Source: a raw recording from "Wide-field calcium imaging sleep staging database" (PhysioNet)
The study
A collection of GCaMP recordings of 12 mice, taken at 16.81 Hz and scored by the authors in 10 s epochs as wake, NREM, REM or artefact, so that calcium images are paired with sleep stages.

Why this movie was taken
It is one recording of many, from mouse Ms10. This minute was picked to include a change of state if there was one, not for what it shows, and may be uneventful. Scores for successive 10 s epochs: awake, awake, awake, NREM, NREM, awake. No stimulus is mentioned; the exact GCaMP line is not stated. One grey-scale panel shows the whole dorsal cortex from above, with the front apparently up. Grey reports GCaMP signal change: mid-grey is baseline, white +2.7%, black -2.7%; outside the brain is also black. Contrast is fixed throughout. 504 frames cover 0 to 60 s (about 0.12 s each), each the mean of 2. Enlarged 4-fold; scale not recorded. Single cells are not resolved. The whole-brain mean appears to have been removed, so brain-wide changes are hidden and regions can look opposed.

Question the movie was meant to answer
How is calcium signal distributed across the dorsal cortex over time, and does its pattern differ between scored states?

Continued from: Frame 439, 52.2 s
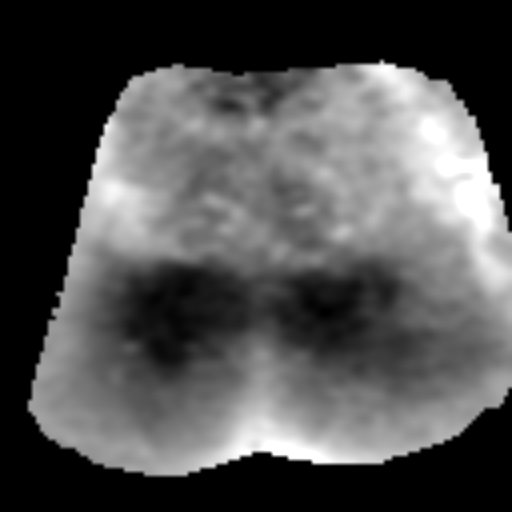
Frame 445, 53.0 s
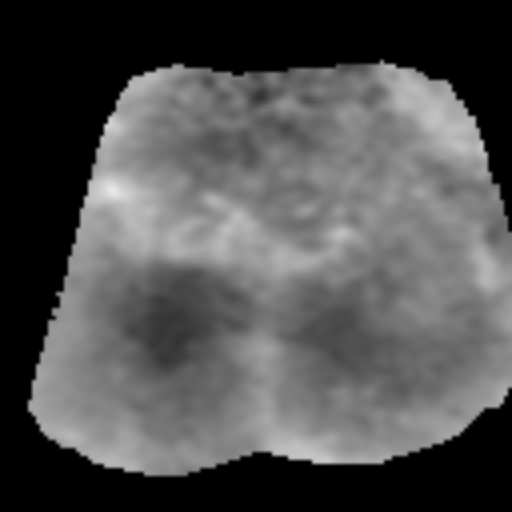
Parietal cortex begins to leave its deep low, probably as neurons regain shared drive and resume firing. Both troughs stay deep until about 52.6 s, then lighten steadily to 53.0 s, faster in the hemisphere with the anterolateral signal, as at 48.2 s. The other side remains clearly low, so recovery is incomplete.

The anterolateral signal collapses first, from 52.4 to 52.7 s, and small dark spots replace its brightest patches. Its earlier loss weakens the tight coupling to the trough I inferred at 48.7 s; vessel displacement or blood absorption probably supplies much of it, though broad firing may also be ending. In the opposite hemisphere, lateral somatosensory cortex peaks near 52.6 s and fades more slowly, more like GCaMP dimming after local firing.

A modest band along medial sensorimotor cortex becomes clearer by 52.6 to 52.8 s and persists as the troughs fill, so the two need not end together. Its neurons may be responding to movement on waking, but no behaviour confirms that.

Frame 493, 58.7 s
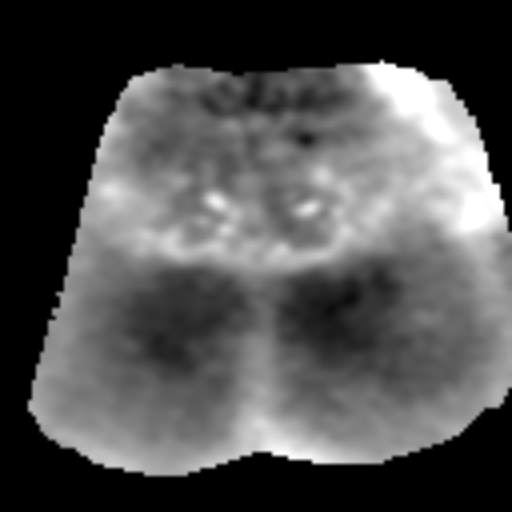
Parietal cortex recovers almost fully and then falls deeply on both sides three more times, in an epoch scored awake. It is back near baseline at 53.5 s, drops to about -1.7% by 54.5 s and eases to -1.2% by 55.1 s. It plunges to about -2.1% at 55.7 s, as deep as at 52.2 s. During the first of these lows, lateral sensorimotor cortex rises while medial motor cortex hardly changes. At 55.7 s a strong bilateral motor and somatosensory band joins it, far stronger in the probable face region of one hemisphere (about 2.5%), and the margins of the cortex shift in the same frame. Both collapse by 56.5 s. Parietal cortex sinks again from 57.6 s to about -1.7% at 58.7 s, bordered by a narrower sensorimotor arc.

The sudden shift at 55.7 s suggests that the mouse moved, so facial or limb movement could be driving sensorimotor neurons there, while parietal neurons lose shared drive and mean removal exaggerates the opposition. Retrosplenial cortex stays nearer baseline in most of these lows, but its anterior part joins at 55.7 s. The recurrence further weakens any sleep-specific reading. The latest lateral signal is continuous with the anterolateral vessel artefact, and the dark frontal pole and bright posterior midline edge suggest displacement, so its neural share is uncertain.

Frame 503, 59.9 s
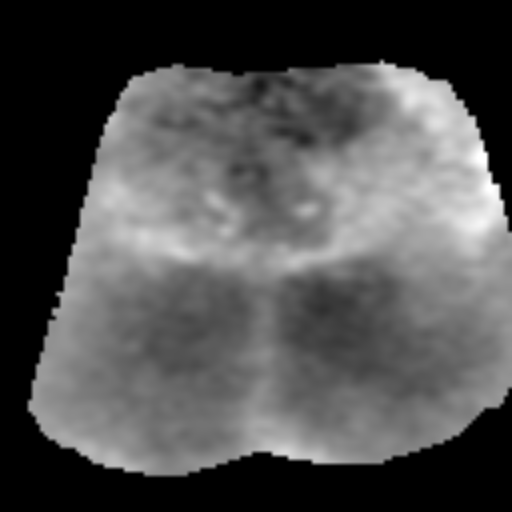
Sensorimotor and parietal cortex begin to leave their paired state as the recording ends. Parietal troughs ease slightly by 59.0 s, then deepen again at 59.3 s as the limb sensorimotor arc reaches its brightest. Both then fade together to 59.9 s, probably as sensorimotor neurons fire less and parietal neurons regain drive. Neither finishes: a thin arc remains, and the trough is deeper on the side with the anterolateral signal, which recovered first at 48.2 and 53.0 s.

At 59.3 s the opposite anterolateral margin briefly blackens while the bright lateral signal breaks up around small dark spots. This two-sided change within about 0.3 s suggests a jolt of brain or vessels, so much of that lateral signal was probably not firing. A movement could also have driven the arc, but no behaviour confirms it.

Across this minute, parietal troughs appear in both scored states. Their average level sinks steadily, from near baseline in the first 10 s to about -0.9% late in the NREM-scored epochs and -1.1% in the last waking epoch, so depth follows time at least as well as state. The pattern alone does not identify NREM, and mean removal may hide brain-wide slow waves that would.

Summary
Each pixel pools calcium from many cortical neurons, whose shared activity reflects callosal and thalamic links and neuromodulatory tone. In this mouse, two bilateral territories repeatedly separated: sensorimotor cortex rose while parietal cortex, sometimes with visual cortex, fell. Brief sensorimotor bursts came at 1.4, 7.4 and 16.1 s, each followed within about a second by a sensorimotor undershoot and high posterior cortex. Bands returned at 20.9 and 23 s, and the strongest medial band built slowly to 28.9 s. Within the NREM-scored epochs, sensorimotor cortex dipped briefly on both sides at 37.0 s, and parietal cortex fell to about -1.7 or -1.8% at 39.8, 43.3 and 48.0 s. After the score returned to awake, it fell to about -2.1% at 52.2 and 55.7 s and was low again to the end. Several events, including those at 16.1, 20.9 and 55.7 s, coincide with sudden shifts at the cortical margins, which suggests movement. Because the mean was removed, a trough may be a smaller rise than elsewhere, so my earlier references to silenced neurons were too strong. Behaviour, arousal and blood volume were not shown.

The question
The movie answers this partly. Calcium signal is organised into paired regions that change together over about half a second to several seconds: it is nearly even at 0.0 s, and split between sensorimotor and parietal cortex at 28.9 s. The movie does not show a clear difference between states. Deep parietal troughs occur in waking (28.9, 52.2 and 55.7 s) and in NREM-scored cortex (39.8, 43.3 and 48.0 s), and the average parietal level sinks through the whole minute whatever the score. In two other recordings of this mouse (Ms10_fc11 and Ms10_fc12), parietal cortex averaged above baseline during NREM, which further argues against the trough as a mark of sleep. Only 20 s of NREM, no REM, coarse scores and mean removal prevent a general conclusion.

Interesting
1. Parietal and sensorimotor cortex move in opposite directions with almost no delay (correlation about -0.6, lag at most about 0.1 s), in both scored states. Parietal cortex clearly leads only in the slow build from 26.1 to 28.9 s; at 37.5 to 39.1 s the changes overlap. I am fairly sure of the timing, but not whether it reflects opposed drive or partly mean removal. Lag analysis across recordings without mean removal, then thalamic recordings, would test it.

2. Midline retrosplenial cortex stays nearer baseline between many paired parietal troughs (48.0 and 58.7 s), although its anterior part joined at 24.2 and 55.7 s. It may receive different input. I am moderately confident, because the sagittal sinus lies there. Atlas registration and electrodes in both areas would test it.

3. Sensorimotor undershoots follow the bursts at 1.4, 7.4 and 16.1 s within about a second, almost one-sided after the first and bilateral but uneven after the others. They could be local suppression, displacement or blood absorbing GCaMP light. Blood volume can rise this fast in awake mice (PMC4517464), but the laboratory has elsewhere corrected for haemoglobin absorption (PMC5648115), and similar lows at 37.0 and 46.8 s follow no burst, so I do not favour blood. Simultaneous reflectance imaging, a calcium-insensitive fluorophore and video of both sides of the body would separate these.

